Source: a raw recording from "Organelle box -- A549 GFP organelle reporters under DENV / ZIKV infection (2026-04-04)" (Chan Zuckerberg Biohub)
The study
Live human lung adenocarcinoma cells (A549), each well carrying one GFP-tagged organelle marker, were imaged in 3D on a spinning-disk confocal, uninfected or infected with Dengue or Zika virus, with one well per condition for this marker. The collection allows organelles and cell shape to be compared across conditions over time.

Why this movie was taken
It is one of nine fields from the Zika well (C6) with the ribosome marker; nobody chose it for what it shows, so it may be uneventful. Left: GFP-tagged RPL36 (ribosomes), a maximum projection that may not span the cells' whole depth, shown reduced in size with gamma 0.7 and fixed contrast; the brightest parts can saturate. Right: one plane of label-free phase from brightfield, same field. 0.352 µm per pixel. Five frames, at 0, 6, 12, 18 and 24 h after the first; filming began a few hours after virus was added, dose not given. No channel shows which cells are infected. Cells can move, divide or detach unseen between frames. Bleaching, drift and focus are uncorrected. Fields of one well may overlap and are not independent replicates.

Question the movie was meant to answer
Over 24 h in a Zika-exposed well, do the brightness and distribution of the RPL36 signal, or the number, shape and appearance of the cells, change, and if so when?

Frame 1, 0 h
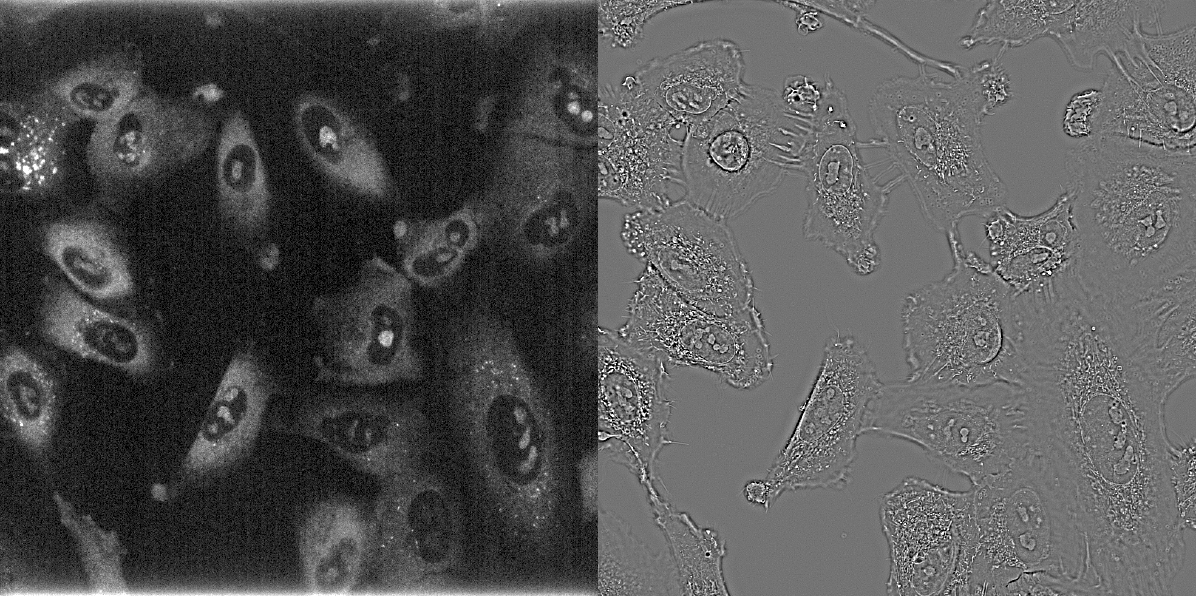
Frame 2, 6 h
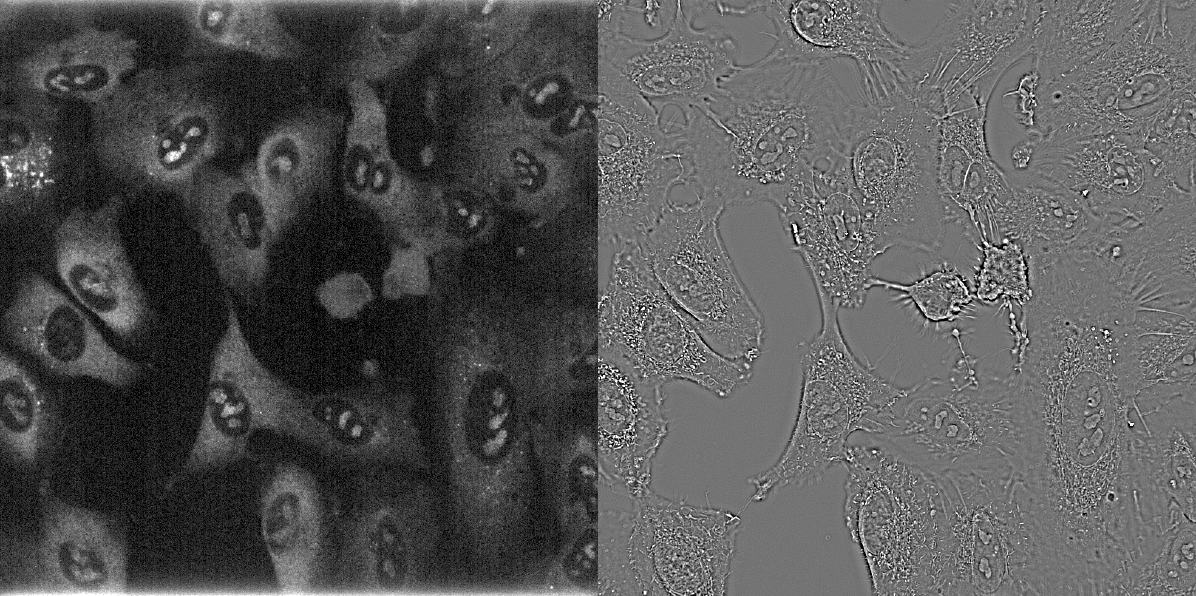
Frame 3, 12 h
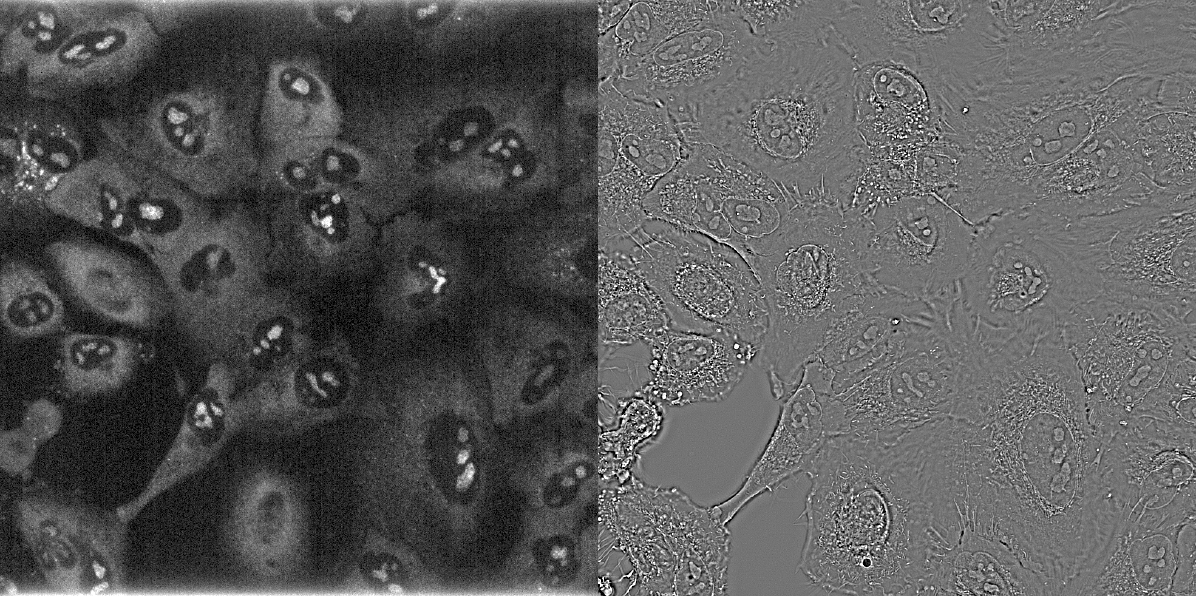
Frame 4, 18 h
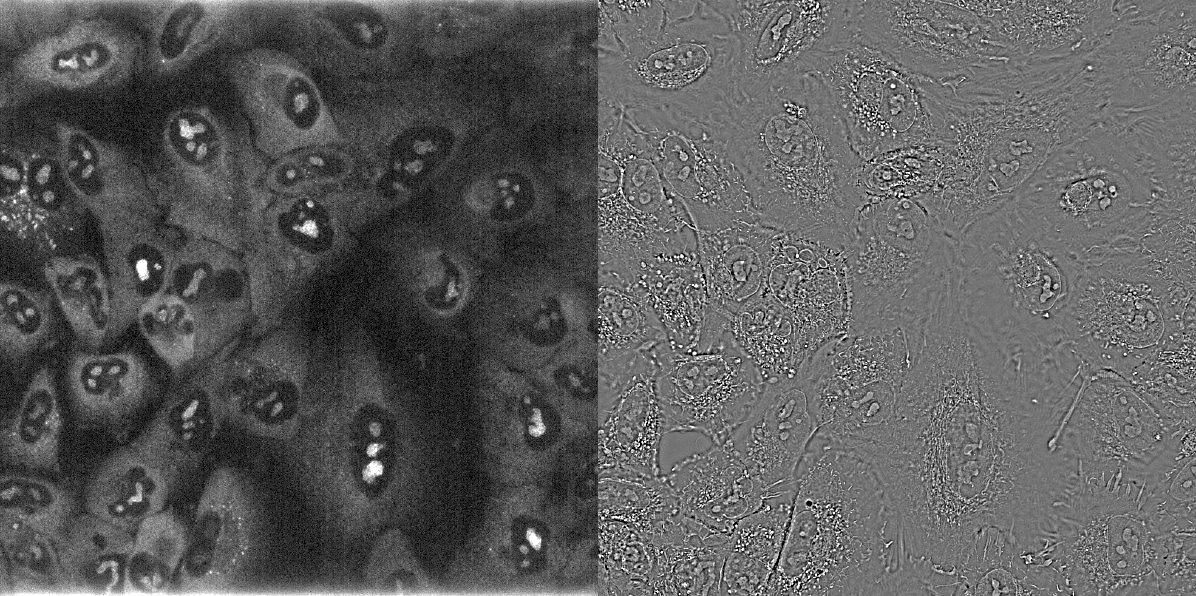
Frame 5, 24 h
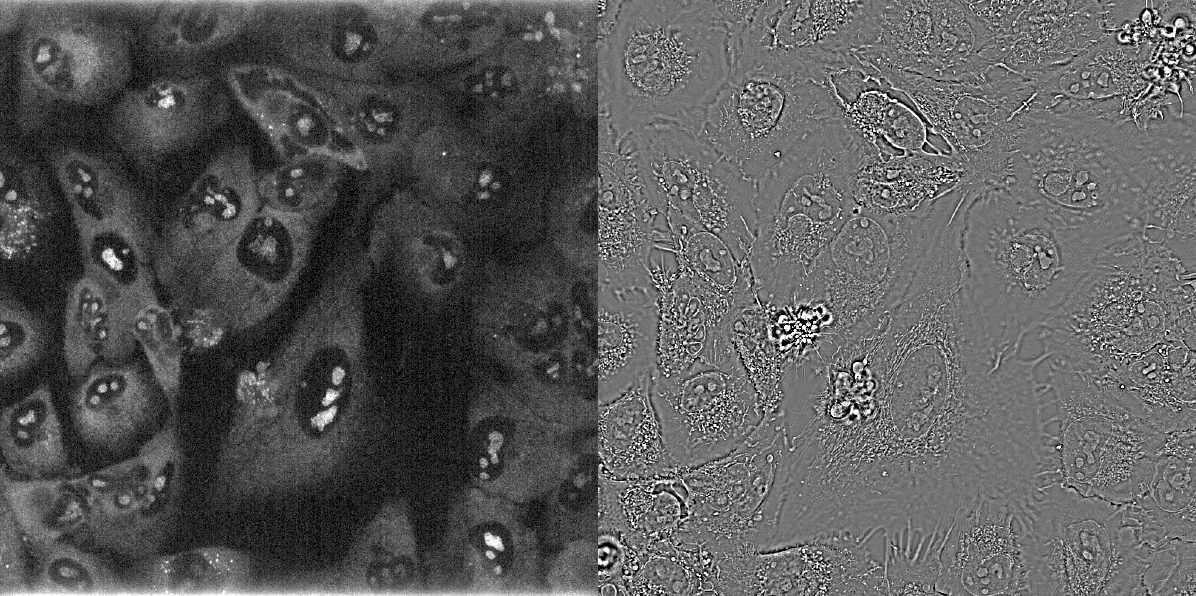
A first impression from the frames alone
A persistent C-shaped nucleus appears where a probable mitotic pair had been, suggesting a mitotic-exit defect. Seen: the C-shaped nucleus with bright nucleoli around an RPL36-rich mass is first recognized at 12 h, beside the place held at 6 h by two compact cells without nucleoli. A curved nucleus remains there at 18 and 24 h. Known: ring- or C-shaped nuclei can form when chromosomes re-envelop around the spindle-pole region after division. Inference: the nucleus may have been bent at mitotic exit, with the mass being ordinary centrosome- or Golgi-side cytoplasm. This competes with the notes' idea that viral membranes press on an existing nucleus. Persistence for 12 h would be long for a normal early-G1 shape. Migration between frames means the lineage is not proven.

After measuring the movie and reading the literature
C-shaped nucleus, probably curved around viral factory
In a Zika-exposed well, one cell keeps a C-shaped nucleus around a granular mass in three frames 6 hours apart; a known viral factory pressing on the nucleus is the likeliest cause, but infection, the mass's identity and any link to a preceding cell division were all untested.

What the mitotic-exit claim needs comes first: tracking between 6 and 12 h. It does not exist, so lineage is untested. The viral-factory alternative needs a viral or ER stain, also absent.

Seen: one cell right of centre has a nucleus bent into a C around a granular mass in three of three frames from 12 to 24 h, in GFP and in a single phase plane, so projection alone is very unlikely. The mass has about three times the RPL36 signal of distant cytoplasm at 12 h but only 1.2 times at 24 h, while the notch stays. At 6 h the same patch holds two compact spiky cells with nearly uniform GFP, fitting a pair in or just out of mitosis, though limited depth could hide nuclei.

The division link gains no support, on small numbers. One possible sister has a compact nucleus. The one other pair followed, in an uninfected field, has oval nuclei nearby 6 h later. One neighbour seems to stay in place with an oval nucleus for 12 h and then a curved one round a mass, no division seen. Identity across gaps is inferred in each.

What recurs is a bounded body beside the nucleus. In label-hidden crops I marked it in 8 of 48 Zika, 1 of 48 uninfected and 1 of 36 dengue nuclei (p = 0.03). This is only suggestive: all eight come from two of three Zika fields, one well per condition, and I had seen the fields beforehand. Results against it: C-shape itself was 5/48, 1/48 and 2/36 (p = 0.20); an uninfected nucleus curves round a bright patch at 24 h; dengue nuclei show milder notches; ZIKV_4 gave no marks; and an automatic measure showed no difference, although it failed to find the target and is discarded.

Nearest known: Zika gathers ER into a round or ring-shaped compartment at the centrosome, with the nucleus 'typically distorted into a concave bean-like shape' in SNB19 cells (PMC8699624). In A549 cells replication vesicles cluster on one side of the nucleus (PMC13288479), and infection raises ribosome association with ER (PMC11637433).

Inference, for this one cell: bent by a viroplasm about 55%; ordinary curved A549 nucleus about 30%; mitotic-exit defect about 8%; both about 5%. The deciding experiment is histone-labelled imaging every few minutes from division, then envelope or dsRNA, pericentrin and lamin staining of the same cell. Little is new: a likely instance of a published phenotype, whose link to division rests on a shared location.

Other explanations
1. Ordinary curved A549 nucleus with centrosome- or Golgi-side cytoplasm, unrelated to infection: about 30%. For: the similar uninfected cell at 24 h; notches in DENV_2; irregular, multilobed nuclei in all conditions; non-significant C count. Against: discrete granular round body in the target by 18-24 h; masses marked more often in Zika.
2. Nucleus bent at mitotic exit (first reader): about 8%. For: compact nucleolus-free pair at the site at 6 h. Against, weakly: lineage unproven; possible sister, n = 1, not C-shaped; one uninfected look-alike pair followed by oval nuclei nearby; one nucleus that curved with no division seen. Needed test, frames every few minutes between 6 and 12 h, does not exist.
3. Both, a freshly divided nucleus moulded by a viroplasm: about 5%; untested.
4. Projection or overlap: about 2%.
Could processing make it? A maximum projection could overlay cytoplasm on a nucleus and mimic a notch, or drop the nuclei of tall compact cells at 6 h. The C-shape is also outlined in a single phase plane at three times, so it is very unlikely to be projection alone; the absence of nuclei at 6 h could partly be. No averaging; gamma was undone before measuring; saturation below 0.2% of pixels.

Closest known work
Nearest: PMC8699624 (opened, passages). Zika in SNB19 cells makes a toroidal or spherical ER viroplasm beside the nucleus, tied to the centrosome; nucleus typically concave, bean-like; DENV-2 forms similar ones. Same: concave nucleus beside a round juxtanuclear mass. Differs: cell type, stained ER/envelope, no mitotic lineage, no RPL36. Left as new: only a live view with a ribosome marker, in one cell, without viral stain.
PMC13288479 (opened, abstract passages only): Zika replication vesicles cluster on one side of the nucleus at the MTOC in A549 cells; nuclear shape not in the returned passages.
PMC10754076 (opened, passages): ER concentrates into perinuclear main replication compartments, 50-300 µm2, live imaging; no nuclear shape in passages read.
PMC11637433 (opened, passages): higher ER-associated fraction of ribosomal subunits in Zika-infected cells; no matching imaging seen.
PMC10822581 (opened, passages): toroidal nuclei as a chromosome-instability marker; closed doughnut, not C-shape.
PMC7072206, PMC5303270 (not opened, abstracts): TPX2 excess disturbs nuclear reformation; Zika causes supernumerary centriolar foci and impaired spindle positioning. They keep a mitotic route conceivable.

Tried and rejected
Automatic segmentation and notch size failed its positive control: the target nucleus was not segmented at any of 3 frames. Its result, which showed no condition difference at 18-24 h (notch above 10%: 14/50 Zika, 7/30 uninfected, 6/25 dengue), is reported but carries no weight. Strict C-shape count not significant. Tracing the wide C of ZIKV_6 backwards was ambiguous. Mean field brightness not used, since density rises.

